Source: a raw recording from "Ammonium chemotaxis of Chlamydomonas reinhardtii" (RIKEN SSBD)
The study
Swimming green algae are washed into ammonium-free medium and placed about 2 mm deep (10^6 cells/ml) in 100 mm dishes between two 20 mm agarose blocks, one with 21 mM NH4Cl and one with none. A gradient develops by diffusion over 24 h under even white light. Wild-type, motility, phototaxis and ammonium-transport mutants and AGG1 transgenic lines were photographed.

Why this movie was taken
It is one of three similar series filed for the phototaxis mutant ptx1 (CC-2894); the same photos are also archived as wild-type CC-125, and a tag by the right column reads 4533 (CC-4533). The strain in each dish is unknown. Six dishes are seen from above. Bottom row: blocks at top and bottom, ammonium block not marked. Top row: no blocks, possibly a phototaxis assay under one-sided light, direction not given. Green is the algae's own pigment and reflects local density, from movement or growth; single cells are not resolved. Ten slots are 3 h apart; only frames 1, 2, 3, 5 and 10 hold photos (0.0, 2.8, 6.2, 11.9, 26.2 h after setup), the rest are black. About 300 µm/pixel. Dishes were cropped, rescaled and tiled; small shifts remain, and exposure, tint and glare vary.

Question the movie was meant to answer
How does the distribution of algae in each dish change over about a day, with and without agarose blocks?

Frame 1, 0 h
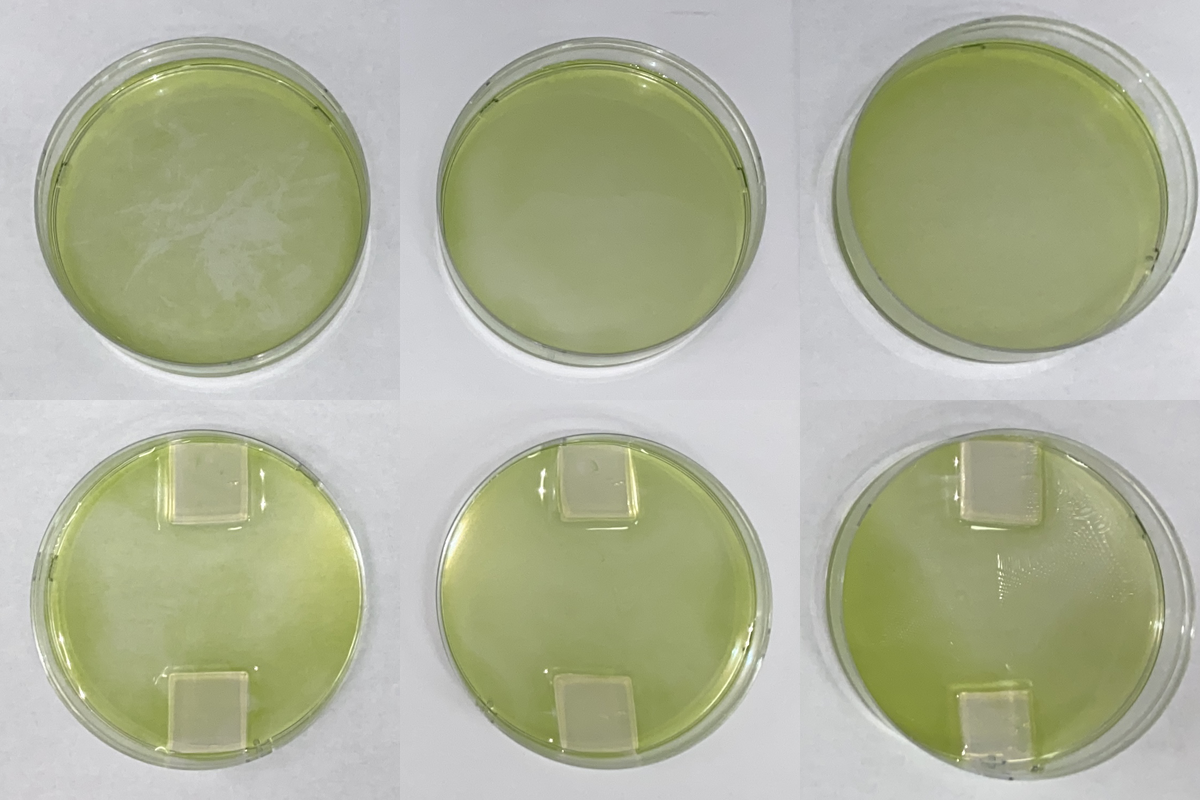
Each dish holds a thin layer of *Chlamydomonas*, single-celled algae that swim by beating two cilia in a breaststroke. A cell steers to light when its eyespot signal changes the balance between the two cilia; in earlier work, ptx1 mutants fail to make this balance shift properly, though they still swim [PMC7616080]. Cells moved to ammonium-free medium lose a preferred nitrogen source, and the experiment asks whether they then gather toward ammonium leaking from one agarose block. At swimming speeds near 80 µm/s in other work [PMC5471259], cells heading straight could cross a dish within an hour. Ammonium diffuses far more slowly: by estimate, low levels reach 1–2 cm in about 3 h, but the far side stays almost free of it for a day. How far the gradient has spread, more than swimming speed, should therefore set where cells can respond.

At setup the algae are broadly dispersed, and pigment tints all six dishes. Two block-free dishes are nearly even; the third has ragged pale patches that may be a surface film or glare. Populations with blocks are already uneven, somewhat deeper in the lower half and, in the 4533-tagged column, denser along one side wall toward the lower block. No cells outline either block, so pouring, fluid depth, early light responses or uneven glare explain this better than ammonium. This is the baseline for judging later redistribution, and its slight lean toward the lower block must be allowed for.

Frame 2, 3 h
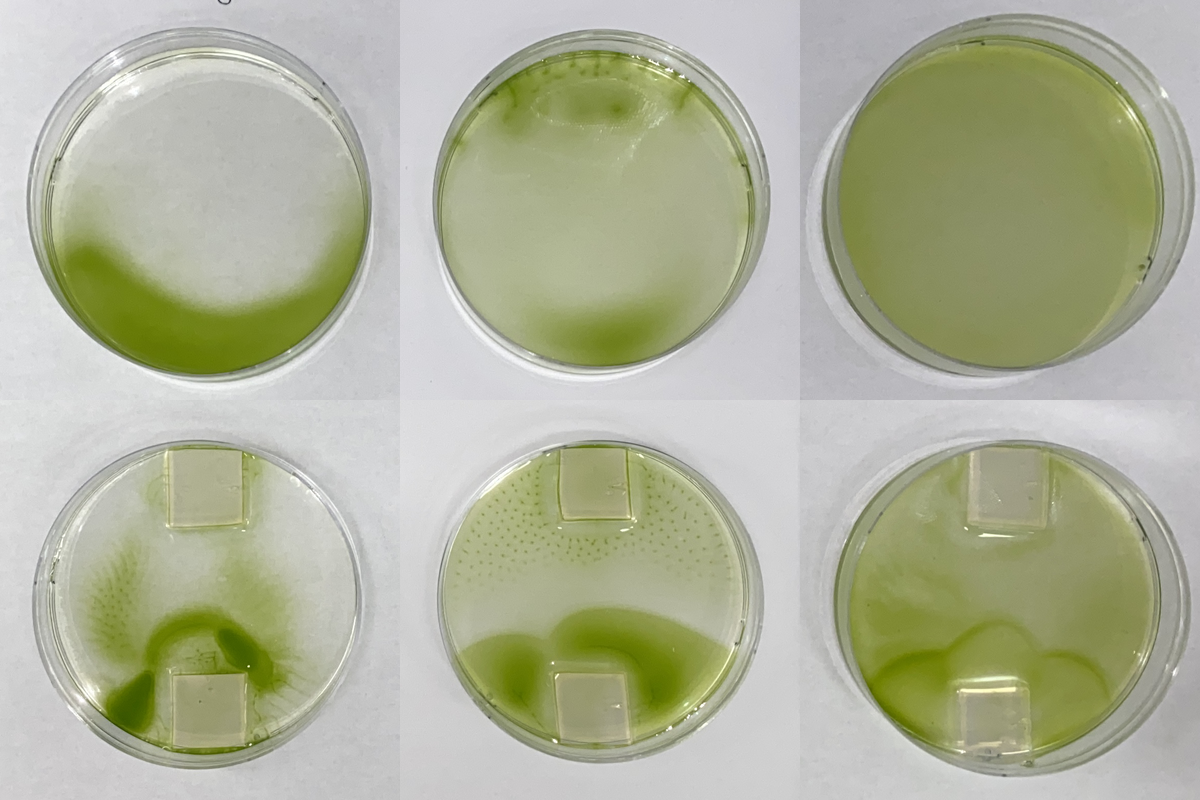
The algae have redistributed strongly within about 3 h. Broad clearing beside dense gatherings points to swimming, since growth alone would not empty regions. In one block-free dish nearly all cells have moved into a crescent along one wall, in the next they gather at two opposite edges, and in the 4533-tagged dish they remain even. If these are light assays, the populations differ in how they respond to light, but one moment cannot show how firm each response is.

In all three block dishes, cells collect around the lower block, as dense clumps and an arc, broad lobes, or thin scalloped bands whose central arc lies about 1.5 cm from the block. That block is probably the ammonium source, though light could contribute; low ammonium levels, perhaps spread by fluid flow, could already reach 1–2 cm. Not every cell has come: in the second block dish, many remain around the upper block, beyond a cleared strip. The 4533-tagged population responds here yet stays even without blocks, hinting that block attraction does not need strong phototaxis. In other work, ptx1 and channelrhodopsin mutants with weak phototaxis still chemotax normally to ammonium [PMC11621555].

The fine dots away from the gatherings are probably bioconvection plumes, formed when cells that swim upward on average make the upper fluid too dense and it overturns [PMC4823988]. That would mean those cells are still motile.

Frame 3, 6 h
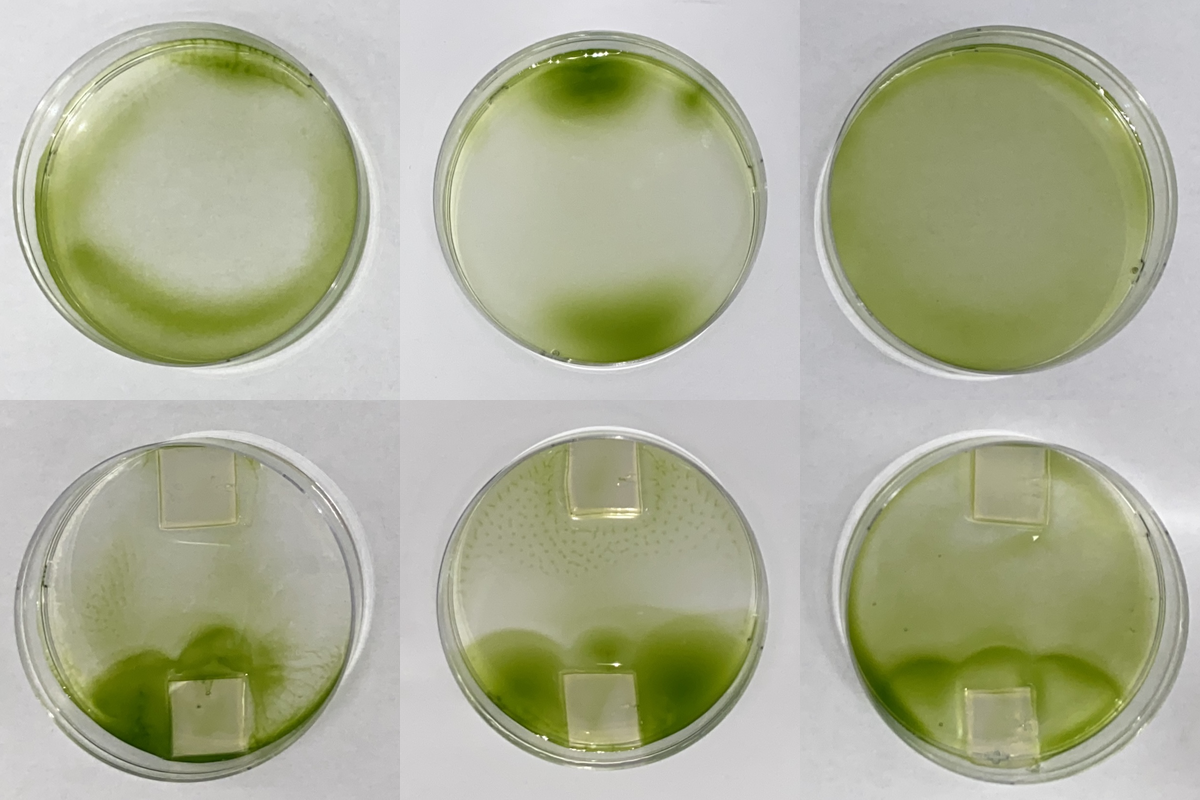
The algae keep gathering around the lower block. In the first block dish, the separate clumps and arc have become broader lobes against the block, and the plumes farther away have faded, so stragglers have probably joined them. The second population now forms three lobes, one in front of the block and one on either side. The 4533-tagged cells keep their scalloped front, but it is denser and has drawn inward, from about 1.5 cm to about 1 cm from the block, with more cells along one wall. A spreading ammonium cloud alone would push a fixed preferred level outward, so the inward shift suggests that cells take up ammonium, come to prefer more of it, or are carried by flow. Lobes facing the block's exposed sides probably follow ammonium leaving each face, shaped by fluid flow.

Without blocks, the first population's crescent has loosened: part survives as an arc standing off the lower wall, thin bands line the sides, and a new dense patch with fine strands has appeared at the upper wall, which was nearly empty before. Its cells still swim, but their directional cue or response has begun to reverse, so the crescent was no lasting preference. The second has sharpened its two opposite gatherings, while the 4533-tagged cells stay nearly even, only slightly denser near the walls. If columns share a strain, the second population's lack of a matching gathering at the upper block favours ammonium over light alone.

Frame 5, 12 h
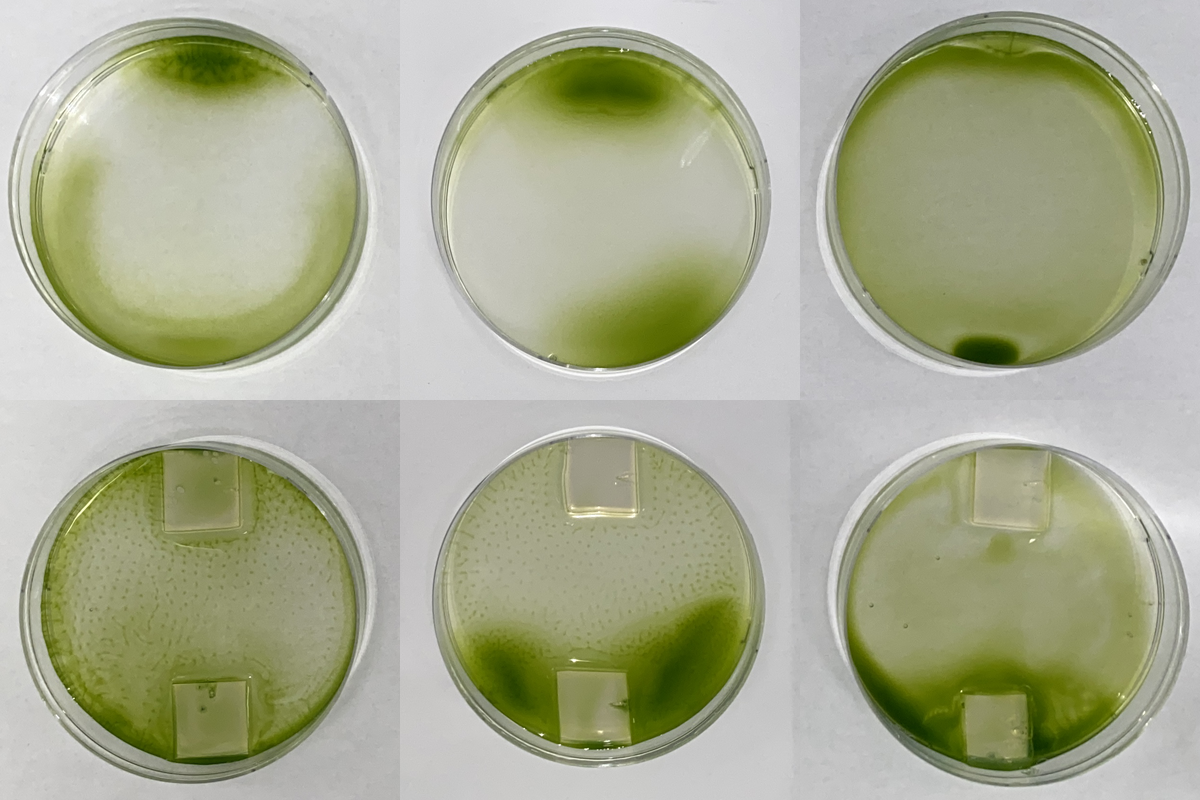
The three populations with blocks have diverged, so ammonium attraction is not uniform or permanent. The first has left its lobes at the lower block and spread across the dish, where plumes now dot nearly the whole layer, though the wall beside the block stays densest. These cells probably still swim but have lost the cue or their response to it. Diffusion alone should not flatten the gradient this soon, so plume mixing, ammonium uptake or a changed nitrogen state are candidates. In other work, cells deprived of nitrogen in the light become gametes and lose ammonium chemotaxis [PMC4844308], although cells beside an ammonium source need not starve. The second population keeps two dense side lobes but has lost the one facing the block, and plumes now reach down toward the block. The 4533-tagged cells have given up their scalloped front and gather close around the block.

Without blocks, the first population's ring fades as cells concentrate at the upper wall, and the second keeps opposite gatherings, the lower one shifted sideways. The 4533-tagged cells are no longer even: they form a compact patch at the lower wall and a dense band along the upper wall, while the centre pales. Two opposite gatherings without any block mean that a cue other than ammonium, perhaps light, can also move these cells.

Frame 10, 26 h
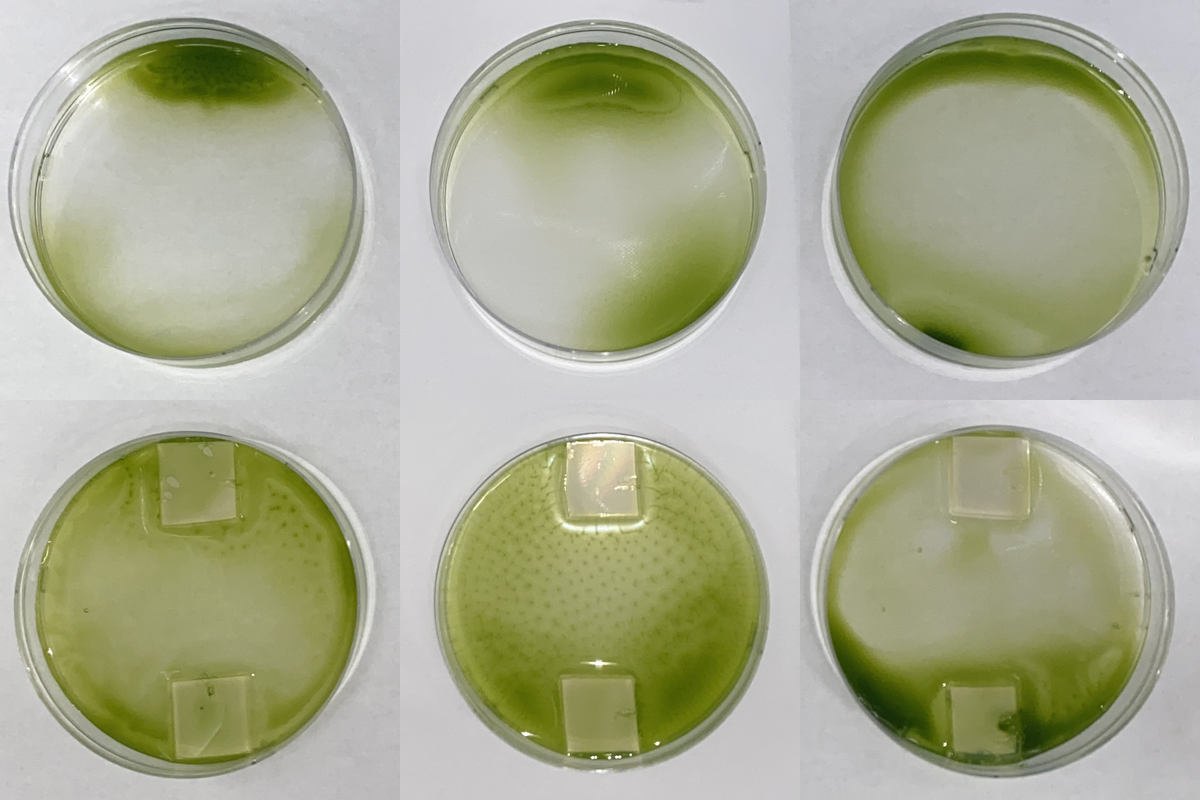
By 26 h the second block population has loosened its gathering but not lost it: its two side lobes have blurred, yet pigment beside the lower block is still clearly denser than in the rest of the dish, while plumes dot most of the layer, so many cells probably still swim. This partly resembles the first population's earlier release, suggesting a delayed weakening of the ammonium cue or response. Both populations now look deeper overall than at setup, whereas the block-free dishes in the same photographs do not, so growth or greening on the supplied ammonium is probable. In the first population, cells have collected around the walls and plumes survive mainly near the upper block; elsewhere cells may have settled or reduced upward swimming.

The 4533-tagged population still crowds the lower block and adjoining wall, so attraction can last a day. Yet its block-free counterpart also keeps a patch at the lower wall, now smaller and shifted toward the same side, so light or flow may help hold cells there. That dish also keeps its band along the upper wall, and its centre has paled further. The other block-free populations remain gathered, the first almost entirely at the upper wall. The 14 h gap hides when these changes occurred.

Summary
*Chlamydomonas* swims with two cilia and can steer by chemical and light cues, so the dish patterns mainly record where motile cells accumulate. At 0 h the algae were dispersed, though the block dishes leaned slightly toward the lower half. By 2.8 h all three block populations had gathered around the lower block, probably the ammonium source, and by 6.2 h they formed lobes or scalloped fronts there. They then diverged. The first population had dispersed by 11.9 h, with plumes across most of the dish. The second kept two dense side lobes at 11.9 h and had loosened them by 26.2 h, though cells stayed densest around the lower block. The 4533-tagged cells closed in on the block and stayed. By 26.2 h the first two block dishes had deepened overall while block-free dishes had not, so growth or greening on ammonium probably contributed.

Without blocks, the first population went from a lower-wall crescent (2.8 h) to a ring with a new upper-wall patch (6.2 h) to an upper-wall gathering (11.9–26.2 h). The second held opposite gatherings from 2.8 h on. The 4533-tagged cells stayed nearly even to 6.2 h, then by 11.9 h formed both a lower-wall patch and an upper-wall band, which persisted. Altered cues or altered cell responses could explain these changes.

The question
The movie answers partly. It clearly shows redistribution: with blocks, algae gather at the lower block by 2.8 h and 6.2 h, then disperse in one dish (by 11.9 h), loosen in a second (by 26.2 h) and remain in the 4533-tagged one. Without blocks, gatherings form at walls, at different times and places, so blocks are not needed for patterning. The early lobed fronts around the lower block have no counterpart in the block-free dishes and recur there in both companion series, which supports ammonium attraction. The movie cannot prove it, because the ammonium block is unmarked and always seems to lie on the same side, light direction and strain are uncertain, each condition has one dish per column, and no photos cover 12–26 h. Density changes also cannot fully separate swimming from growth.

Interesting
1. The early fronts bulge around the block's exposed faces, and the 4533-tagged front draws in from about 1.5 cm (2.8 h) to 1 cm (6.2 h) and then onto the block. Cells may track a preferred ammonium level that moves inward as they consume it; flow or a changing preference are alternatives. In a companion series this front was still arched well away from the block at 12 h, so its pace varies. Confidence: moderate for the shape, low for the cause. Test: vary block ammonium, map ammonium over time, use transport mutants and trace flow with beads.

2. Plumes spread as gatherings dissolve or loosen in the first two block populations. Released cells may resume upward swimming and bioconvection, or plume mixing may itself erode the gradient. Confidence: moderate that these are plumes, low on causality. Test: film from the side, suppress convection in shallower layers and add fresh ammonium to dispersed cells.

3. The first block-free population moves from the lower to the upper wall, starting by 6.2 h, and does so again in both companion series, so chance flow is unlikely. If light is one-sided, phototaxis may have changed sign, as reactive oxygen species can cause in other work [PMC8309459]; a repeated change in lighting or a systematic flow could also explain it. Confidence: high that the shift recurs, low for the cause. Test: record light direction, rotate dishes, alter redox state and compare eyespot mutants.

